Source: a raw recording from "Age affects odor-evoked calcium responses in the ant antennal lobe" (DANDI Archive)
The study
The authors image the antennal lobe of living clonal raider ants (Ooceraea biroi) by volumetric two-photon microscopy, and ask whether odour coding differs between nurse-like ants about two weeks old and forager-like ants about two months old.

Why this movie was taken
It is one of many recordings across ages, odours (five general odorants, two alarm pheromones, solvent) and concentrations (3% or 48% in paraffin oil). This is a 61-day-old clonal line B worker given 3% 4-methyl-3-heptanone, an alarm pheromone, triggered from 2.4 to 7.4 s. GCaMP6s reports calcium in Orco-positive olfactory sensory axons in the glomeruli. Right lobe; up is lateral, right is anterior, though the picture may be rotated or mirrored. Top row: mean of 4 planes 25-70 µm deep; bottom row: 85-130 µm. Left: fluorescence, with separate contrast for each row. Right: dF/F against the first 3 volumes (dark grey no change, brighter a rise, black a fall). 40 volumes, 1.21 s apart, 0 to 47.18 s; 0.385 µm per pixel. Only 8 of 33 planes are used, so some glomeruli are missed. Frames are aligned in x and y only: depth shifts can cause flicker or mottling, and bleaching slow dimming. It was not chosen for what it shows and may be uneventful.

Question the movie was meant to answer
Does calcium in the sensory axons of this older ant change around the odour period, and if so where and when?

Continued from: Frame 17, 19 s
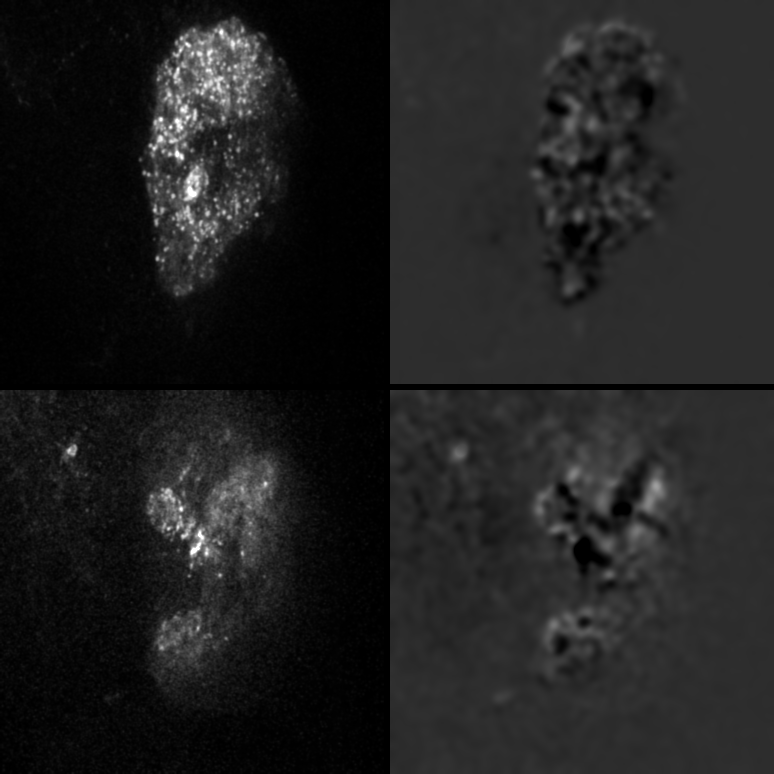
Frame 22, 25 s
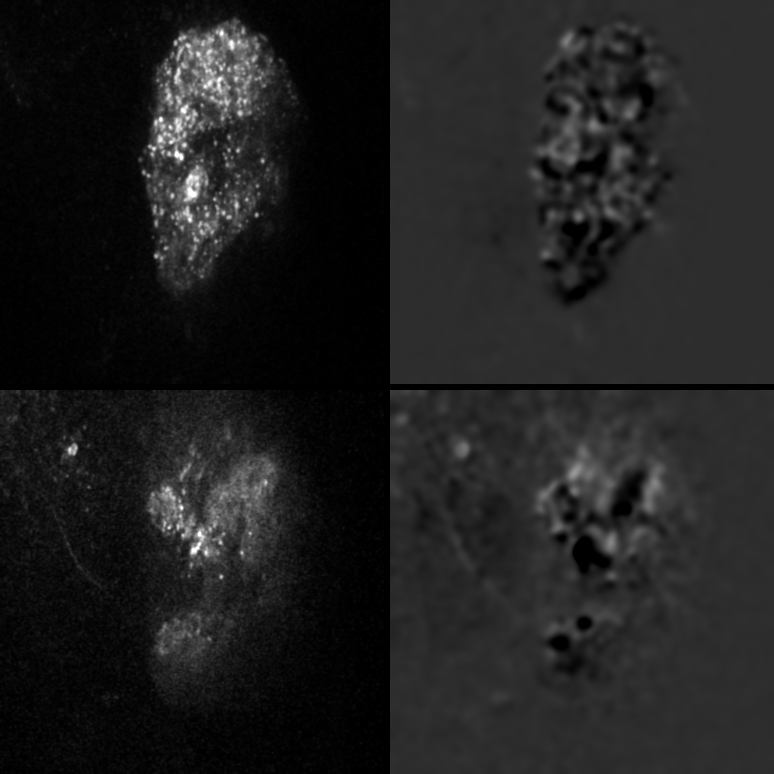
The sensory axons still show no odour-locked calcium rise up to about 18 s after the odour ended, and the lobe keeps shifting back and forth around its displaced position. In the deep medial cluster, the pale meshwork weakens by 21 s, rebuilds to 24 s and is gone again at 25 s, while its two dark spots stay in place. Its last loss, within one volume, is fast for GCaMP6s decay and fits small depth movements, though brief spontaneous firing cannot be excluded.

Posterior to the clusters, a long, thin, curved process emerges faintly and is clearest by 25 s. Probably a fibre or the wall of a trachea is entering the imaged planes; its identity is unknown. The posterior point persists without its branches, as expected if its body never left the planes and only its activity had subsided.

The superficial medial tip loses its pale centre and darkens along its outer edge, suggesting that this edge has moved out of the imaged planes. The central knot's loss persists.

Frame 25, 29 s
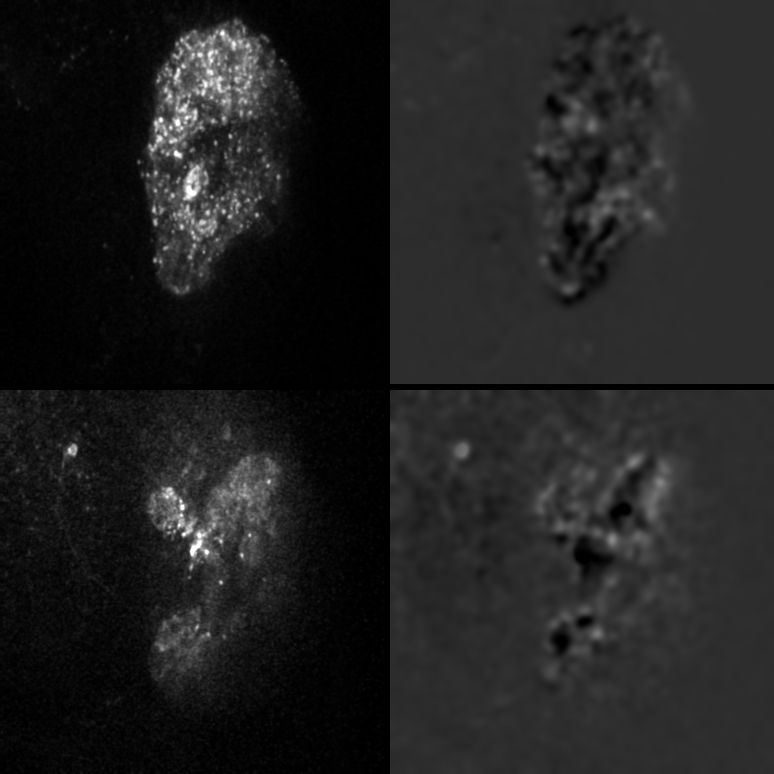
The lobe seems to move partway back toward its starting depth, while no sensory-axon glomerulus shows an odour-locked calcium rise up to about 22 s after the odour ended. By 29 s the central knot's long-standing loss has shrunk, the round cluster's light and dark flecks have weakened, and the coarse superficial patches have become finer. The long posterior process fades at 28 and 29 s, so its appearance was brief, while the posterior point persists and gains a faint tail.

In the superficial planes, the brightest glomerulus keeps its dense crescent of terminals at one end and a streaky, dimmer remainder, while a smaller one medial to it looks like a ring. In honeybees, many sensory axons end mainly in the outer regions of a glomerulus (PMC4148592), so the planes may cut the smaller one near its middle.

The deep medial cluster's pale meshwork returns at 27 s and persists to 29 s around the same dark spots. Spontaneous firing remains possible, but the simultaneous changes elsewhere favour movement.

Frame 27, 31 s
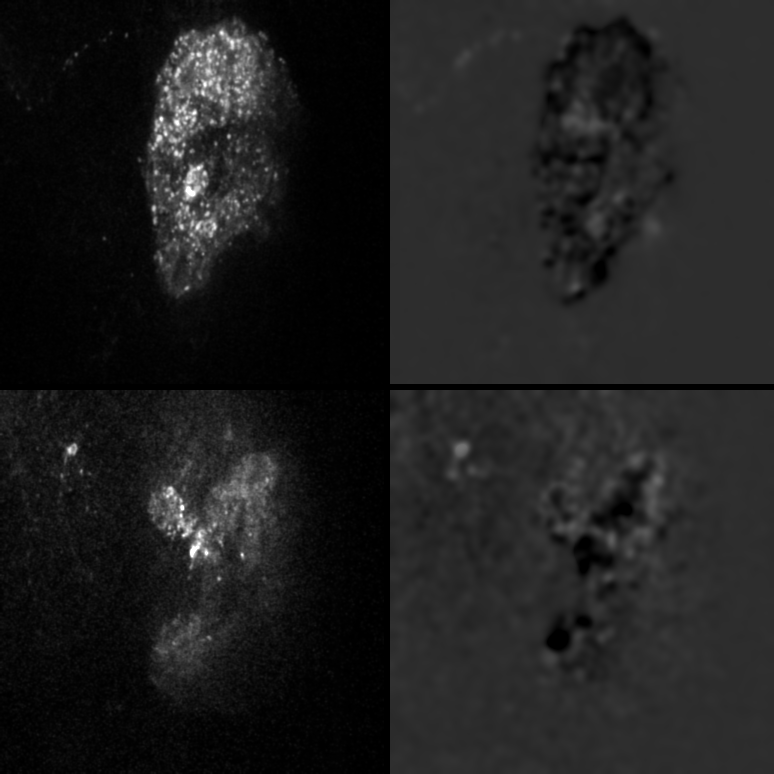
The lobe shifts again, and no sensory-axon glomerulus shows a convincing calcium rise about 24 s after the odour ended. Superficial terminals dim by about 9% overall, most along the lateral and anterior margins, roughly as much as at 5 s, though their fine pattern is not the same, so the tissue has not simply returned to that position.

The thin beaded process posterior to the superficial neuropil reappears, building since about 28 s, and the deep posterior point regains short, faint branches. The beaded process reaches less than half its earlier peak and the branches only a small fraction of theirs. This weaker recurrence without odour could be a spontaneous event in the same processes or their partial entry with the shift; it does not by itself explain the much larger rise around the stimulus.

The brightest glomerulus keeps its form and shows no dF/F rise. In the deep planes, the medial cluster's pale meshwork fades around a persistent dark spot, while the losses in the central knot and anterior cluster spread toward each other.

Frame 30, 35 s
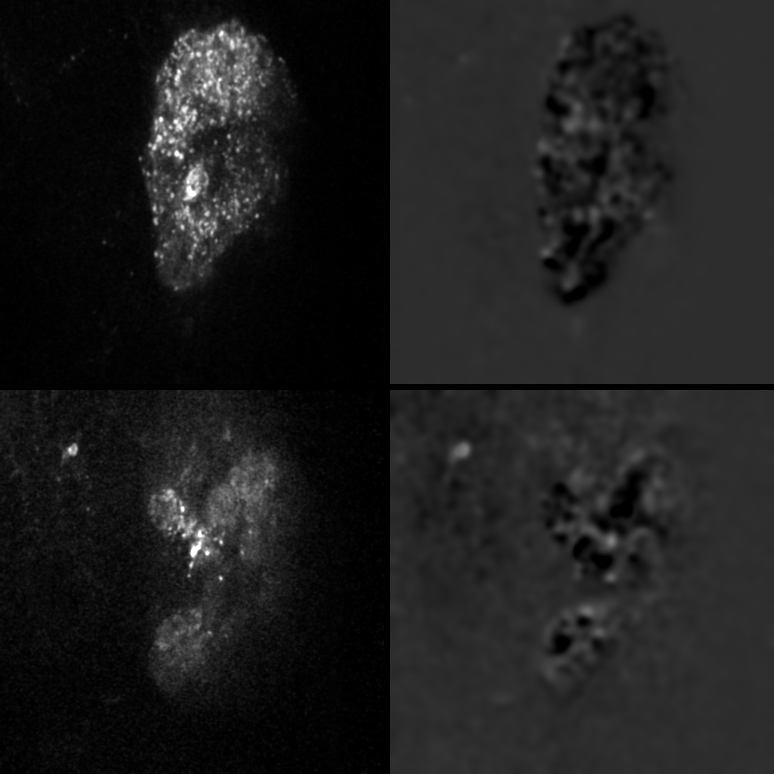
The lobe shifts again, mainly in its medial part by the end, and the sensory axons show no odour-locked calcium rise about 28 s after the odour ended. The superficial neuropil partly recovers at 33 s, then dims again, so it is still moving. By 35 s its medial third darkens in coarse patches, and the terminals just medial to the brightest glomerulus thin out. Meanwhile the deep medial cluster gains a pale rim and meshwork, begun by 34 s, around its persistent dark spots. The same pairing of superficial loss and deep gain appeared at 19 s, so it probably reflects recurring displacement. Reduced calcium in some superficial axons cannot be excluded.

The losses in the round and anterior clusters deepen, so the lobe remains away from its starting depth. The superficial beaded process fades back to its starting level over these volumes and the posterior point sheds its faint branches, undoing their appearance at 31 s while the point itself stays.

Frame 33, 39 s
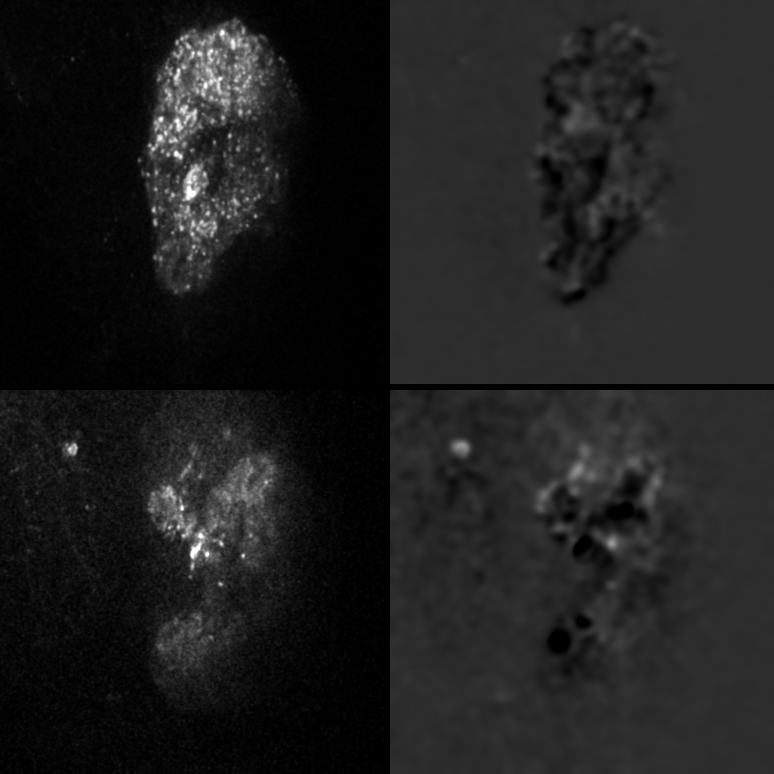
The lobe shifts again in stages, and no sensory-axon glomerulus shows an odour-locked calcium rise about 32 s after the odour ended. The deep medial cluster loses its pale rim and meshwork within one volume, by 36 s, and its two dark spots then persist. The superficial medial third stays dark through 38 s and recovers only partly by 39 s, while the small ring of terminals medial to the brightest glomerulus reappears. Because the two reverse at different times, the superficial-loss and deep-gain pairing I stressed at 35 s is not a fixed link; the tissue probably tilts or deforms as well as sliding in depth.

By 39 s the round cluster gains a pale rim, and a thin strand brightens lateral to it within diffuse signal. Axons and neuropil from another depth probably enter the planes there. Spontaneous calcium in that strand is possible, but the neighbouring losses in the central knot and anterior cluster favour displacement.

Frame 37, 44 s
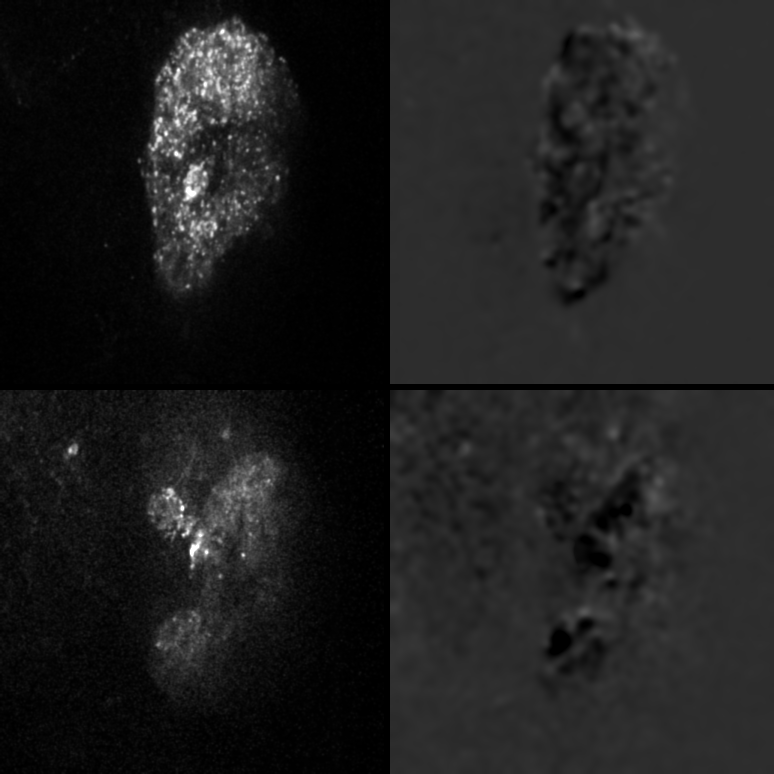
The lobe moves again, and no sensory-axon glomerulus shows an odour-locked calcium rise about 36 s after the odour ended. The round cluster's pale rim and the strand lateral to it weaken at 40 s, partly return at 41 s and are largely gone by 42 s. Such switching supports neuropil crossing the imaged planes over spontaneous firing in that strand.

The deep medial cluster loses signal in a third patch at 41 s, then shows diagonal dark and pale bands by 44 s, much like those at 11 s. Their return so long after the odour suggests a recurring position of the tissue rather than a decaying response.

The posterior point fades almost to its starting level, and the superficial medial third recovers to finer mottling. The losses in the central knot and anterior cluster nevertheless persist, so the lobe is only partly restored; lower calcium or bleaching could contribute there.

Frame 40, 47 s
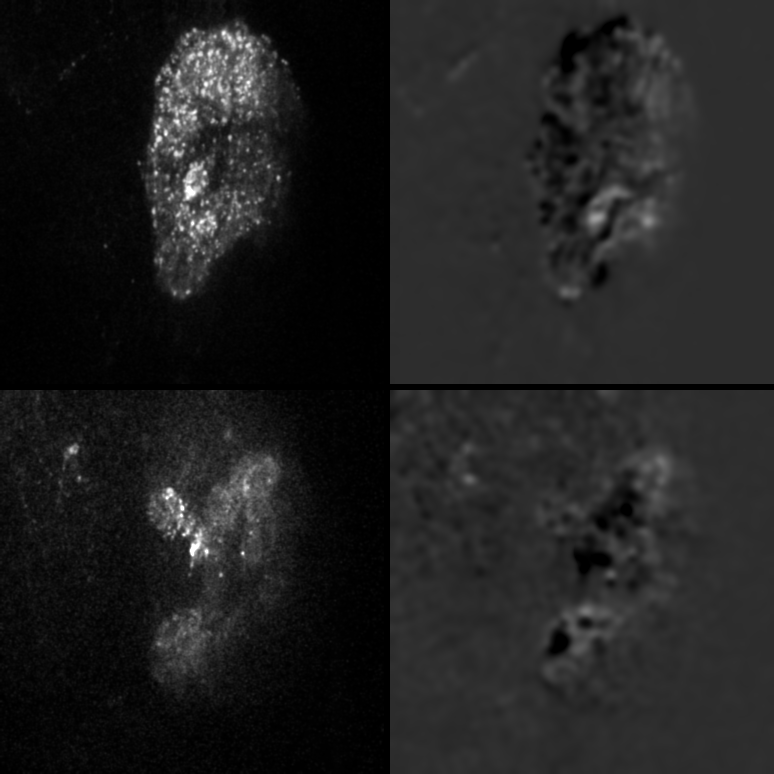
The superficial part of the lobe moves abruptly in the last volume, so the partial restoration at 44 s did not last; the deep pattern changes less. The superficial beaded process reappears faintly, the posterior point, compact at 45 and 46 s, regains a faint branch, and the lateral superficial margin darkens while the anterior side brightens. The deep medial cluster also regains its pale meshwork around its dark spots.

The superficial axons anterior and medial to the brightest glomerulus show their strongest local rise noted so far, a bright arc and marginal spot, about 40 s after the odour ended. The dark streak between them and the simultaneous changes elsewhere favour displacement; spontaneous firing is possible, but the movie ends before persistence can be tested.

Overall, no sampled glomerulus shows a convincing calcium response to 3% 4-methyl-3-heptanone. The deep rise at 7 to 8 s remains ambiguous, and the clearest stimulus-timed change is the brightening and slow fade of the posterior processes outside the glomeruli. Movement or unsampled planes could hide small responses. This single trial cannot show an age effect.

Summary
Olfactory neurons in the antenna send Orco-positive axons to antennal lobe glomeruli, where neurons sharing a receptor generally converge. Odour-driven spikes let calcium into the terminals, and GCaMP6s reports that presynaptic calcium. From 0 to 2 s the whole lobe swung by several per cent with fine speckle. From 4 s the deep medial cluster lost about a fifth of its signal and then recovered, while a beaded superficial process and a branched deep one, both posterior to the glomeruli, began to brighten. These climbed together to about four to six times their early level by 8 s, fell to little over half of peak by 11 s and were near their start by 17 to 19 s. At 8 s the deep lobe also rose by about 16%, and its medial cluster by about 30%, but this fell below baseline by 11 s, leaving spots and bands. The lobe then shifted repeatedly until 47 s, with paired gains and losses at the edges of structures; the posterior processes returned only weakly at 31 and 47 s. Tissue moving through the imaged planes explains most changes inside the lobe; bleaching or small calcium changes may contribute.

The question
The movie answers only partly. No sampled glomerulus filled with calcium during the odour and then faded in place, so I saw no convincing response to 3% 4-methyl-3-heptanone. The best glomerular candidate is the deep medial cluster at 8 s. It rose broadly over its own terminals, but only about a second after the odour ended, together with the rest of the deep lobe. A second recording of this ant with the same odour shows no matching deep rise, so movement remains likelier. The clearest change timed to the stimulus lies outside the glomeruli, in the posterior processes, and is probably calcium. The same ant shows a similar rise with isopropanol but only a weak one in the repeat pheromone recording, so it is neither specific to the pheromone nor reliable. Only 8 of 33 planes are shown, so others could hold a response. One trial cannot show an age effect.

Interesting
1. The posterior processes brightened in place around a persistent body, at two depths at once, and faded smoothly over about ten seconds while the lobe jumped about. At 8 s the superficial lobe looked most like 0 s, when the beaded process was barely visible. I favour calcium, with moderate confidence; local movement provoked by the stimulus remains possible. The branched body may be a cell type other than an olfactory neuron, responding to airflow or arousal. A calcium-insensitive marker, full-depth imaging and solvent or blank-air trials would separate these.

2. Lobe shifts continued after the trigger but also came before it and long afterwards. The odour may have made the ant move, but coincidence is plausible; confidence is low. Filming the body or recording muscle activity across randomised pheromone, solvent and blank trials would test it.

3. One superficial glomerulus stayed brightest throughout, with a dense crescent of terminals at one end. It could have densely packed axons, more indicator or high tonic calcium. The brightness is clear; its cause is not. Axon and synaptic staining would test the arrangement, and silencing antennal input while imaging would test tonic activity.

